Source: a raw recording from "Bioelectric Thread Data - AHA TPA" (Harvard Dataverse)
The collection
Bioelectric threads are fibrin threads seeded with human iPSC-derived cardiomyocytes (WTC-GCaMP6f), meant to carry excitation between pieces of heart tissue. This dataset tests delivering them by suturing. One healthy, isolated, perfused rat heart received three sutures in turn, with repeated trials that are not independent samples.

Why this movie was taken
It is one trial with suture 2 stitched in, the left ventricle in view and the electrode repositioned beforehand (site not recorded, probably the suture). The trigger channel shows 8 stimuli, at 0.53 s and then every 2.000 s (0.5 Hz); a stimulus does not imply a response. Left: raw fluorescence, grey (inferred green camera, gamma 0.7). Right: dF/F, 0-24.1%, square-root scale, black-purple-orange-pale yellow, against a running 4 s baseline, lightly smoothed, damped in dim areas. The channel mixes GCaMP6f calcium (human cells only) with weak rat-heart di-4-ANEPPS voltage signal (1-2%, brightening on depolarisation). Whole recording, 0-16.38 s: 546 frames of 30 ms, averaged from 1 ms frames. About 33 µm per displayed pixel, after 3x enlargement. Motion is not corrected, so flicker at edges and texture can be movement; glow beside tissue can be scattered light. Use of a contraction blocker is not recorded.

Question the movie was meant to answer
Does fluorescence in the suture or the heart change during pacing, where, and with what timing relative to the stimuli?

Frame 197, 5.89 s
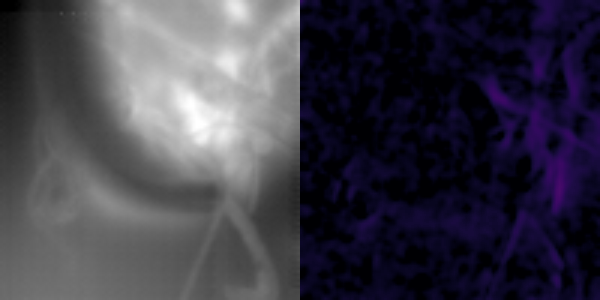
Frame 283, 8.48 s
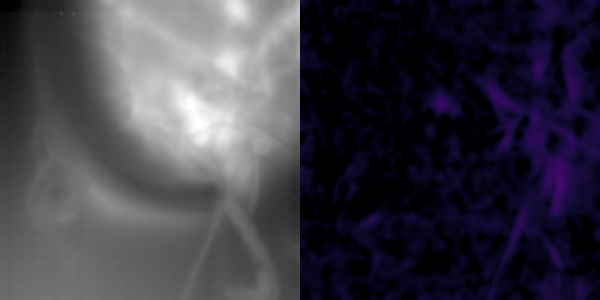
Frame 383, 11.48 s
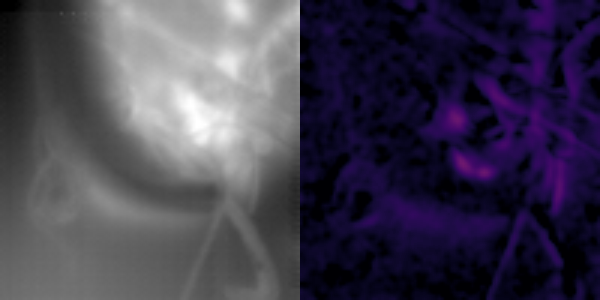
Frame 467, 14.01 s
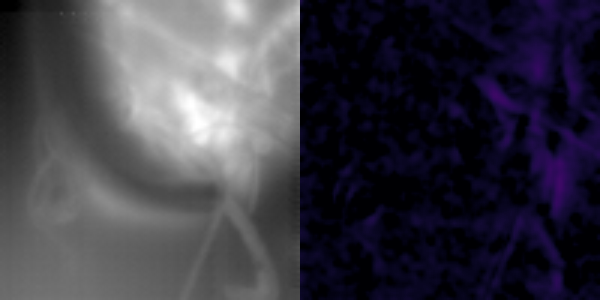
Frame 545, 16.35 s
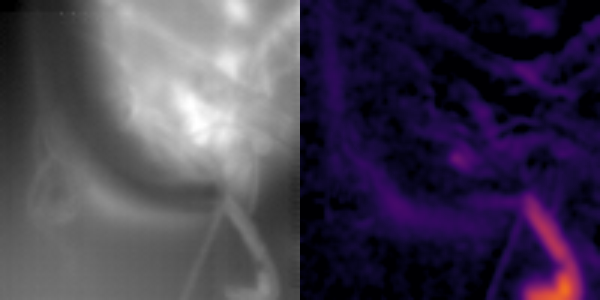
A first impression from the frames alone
The crescent leads the strand twice by nearly the same lag, but was absent in the first strand event. The notes' traces put the crescent about 0.12-0.13 s ahead of the strand's heart end near 11.5 and 15.8 s. The frames agree: at 11.48 s the crescent is lit while the strand is dark, and at 15.87 s the crescent is well lit while the strand is still filling. At 0.93 s the strand is at full signal and the crescent site is dark. A repeated lag suggests a real link, perhaps slow conduction along hidden thread that can fail or be bypassed, but two events cannot exclude a shared trigger. The first strand event also began about 0.12 s after the stimulus, the same size as this lag; that match is probably coincidence, but could mean a common slow stretch of thread leading into the strand.

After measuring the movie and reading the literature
Two human-cell sites fire together, swapping order
Two stretches of human heart cells on a thread sewn into one rat heart lit up about a tenth of a second apart in six of seven strand events, the outer strand first in the two earlier events and the part in the heart wall first in the four later ones, which suggests, but does not prove, a slow and unreliable link.

A fibrin thread carrying human cardiomyocytes was stitched through a rat ventricle. Two of its parts light up strongly: a crescent inside the heart outline and the free strand beyond the exit. The first reader saw the crescent lead twice by about 0.12 s and miss the first strand event.

That is right. In movie 017 the crescent led in two of three events, by 98 and 121 ms as a whole and by 134 and 139 ms at its right end. In the first event it stayed at or below 0.6% while the strand reached 23%. The lag is less uniform than it looks: the left tip led by only about 66 and 105 ms.

Other recordings change the reading. In 013 (unpaced) and 014, one event each, the strand fires first and the crescent follows, from about +45 ms beside the exit to +120 ms at its far tip. In 016 only the far tip responds, weakly, about 0.1 s before each of two strand events, and once alone. In all, six of seven strand events have a crescent partner; only four have a strong one. Chance pairing is unlikely either way (p at most 8e-5). Neither stimuli (p = 0.13) nor the heartbeat (p about 0.76) clearly set the timing, though these are weak tests. The first event's stimulus latency is best taken as coincidence.

What changed between the orders is the crescent stretch nearest the exit: about 11-23% signals in 013/014, under 4% in 017, with the crescent's other edge unmoved and heart texture aligned within 0.3 pixel. I infer, untested, that these cells were injured or uncoupled around an electrode repositioning; the dataset record mentions cell shearing.

The mechanism is not settled. A link is likely (about 70%). But in all four strong crescent events the strand-facing end leads the far tip, by less than one frame at the foot of the rise, and the strand always runs outward. So the visible crescent does not simply conduct toward the strand. A hidden segment near the exit driving both pieces fits about as well as direct conduction. The 30 ms averaging cannot create the lag or its reversal, but a flat view cannot show whether the thread is continuous. The 1 ms frames, histology and cutting the segment remain undone.

Varying activation and slow conduction in grafts are known (PMC7523067), as are fragmented patches (PMC4498815) and intermittent graft-host coupling with delays near 90 ms (PMC12477673). I found no report of two pieces of one sutured thread pairing with a swapped leader. It is a new case of a known kind: one heart, one suture, seven strand events.

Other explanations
1. Hidden common focus near the exit with unequal delays (about 35%, a sub-form of the link). For: both pieces run away from the exit in all 4 strong events. Against: in 013/014 (2 of 2) E-D-C-A follow the strand's heart end at increasing delay, as direct spread would.

2. Direct conduction in either direction (about 35%). For: lags of the same order both ways at C, 87-91 and 134-139 ms. Against: direction within the crescent does not reverse in 017; the lag differs by about 50% between the two orders.

3. Shared trigger (about 20%). Stimulus: 6 strand events in paced records came 0.15, 1.01, 1.30, 0.99, 0.92, 0.78 s after a pulse, circular test p = 0.13. This does not exclude weak clustering near 1 s, i.e. a long-latency influence, but one pair (013) is unpaced. Rat beat: phases scattered, R = 0.20, p about 0.76. Seven events are too few to exclude weak locking; mechanical or field coupling through the rat muscle is untested.

4. Coincidence: p <=5e-6 for all, <=8e-5 for strong events only. The pairing window was chosen after seeing the data.

5. Imaging artefact: see tried_and_rejected; not supported for the crescent. The bar left of the exit follows the strand's time course and is probably reflection or scatter.

6. The first event's stimulus latency as a common slow stretch: 1 of 6 within 0.3 s of a pulse, about 0.9 expected by chance. Probably coincidence.

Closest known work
Nearest: PMC7523067 (opened, passages): GCaMP3 hESC-cardiomyocyte grafts in guinea pig hearts. Same: firing independent of host and stimuli, slow conduction (<10 cm/s), activation patterns varying beat to beat, and two graft regions uncoupled from each other. Differs, and what is left as new: 2-week injected grafts, no sutured thread, no near-fixed lag between two pieces whose order swaps.

PMC4498815 (opened, passages): hESC patches on rat heart uncoupled from host; one patch had sub-regions of distinct GCaMP activation, attributed to fragmentation. Differs: no time-locked pairing or reversal in the passages read.

PMC12477673 (opened, passages): acutely implanted mini-EHTs intermittently entrained to rabbit heart, delay 89±50 ms, without gap junctions. Same: acute, intermittent, about 0.1 s. Differs: graft-host, not graft-graft.

PMC6004416 (opened, passages): cardiomyocytes on fibrin microthreads conduct at 3.7 (day 7) to 24 cm/s (day 21) in culture; strand speed fits. Differs: not sutured into heart.

PMC5003011 (abstract only): hMSC-seeded fibrin sutures in rat infarct; no electrical data in the abstract.

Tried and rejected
- Averaging, projection, processing: averaging 1 ms frames to 30 ms blurs but cannot reverse a 90-140 ms (3-5 frame) lag; it does limit within-crescent order (below one frame at the foot). The running baseline and smoothing of the dF/F panel cannot explain it, since the raw panel with fixed pre-event beats gives the same lags. A 2D view hides depth, so thread continuity between the sites cannot be judged. The movies are whole recordings, so events were not lost to excerpting, but five recordings of about 16 s are a small sample.
- Whole-heart shift or thread sliding as reason for the shorter crescent: not supported.
- Stimulus locking: p = 0.13; beat locking: p about 0.76; both weak tests.
- Upper spot (51,34) as initiator: slow 0.4-0.9% humps mostly unrelated to strand events; one precedes a pair.
- First running-median baseline distorted the last 017 event; replaced.
- 016 tip events are weak, timing noise ±8-23 ms; other 016 crescent values are unusable.
- First draft used onsets set partly by eye for the shuffle; repeated with automatic peaks.

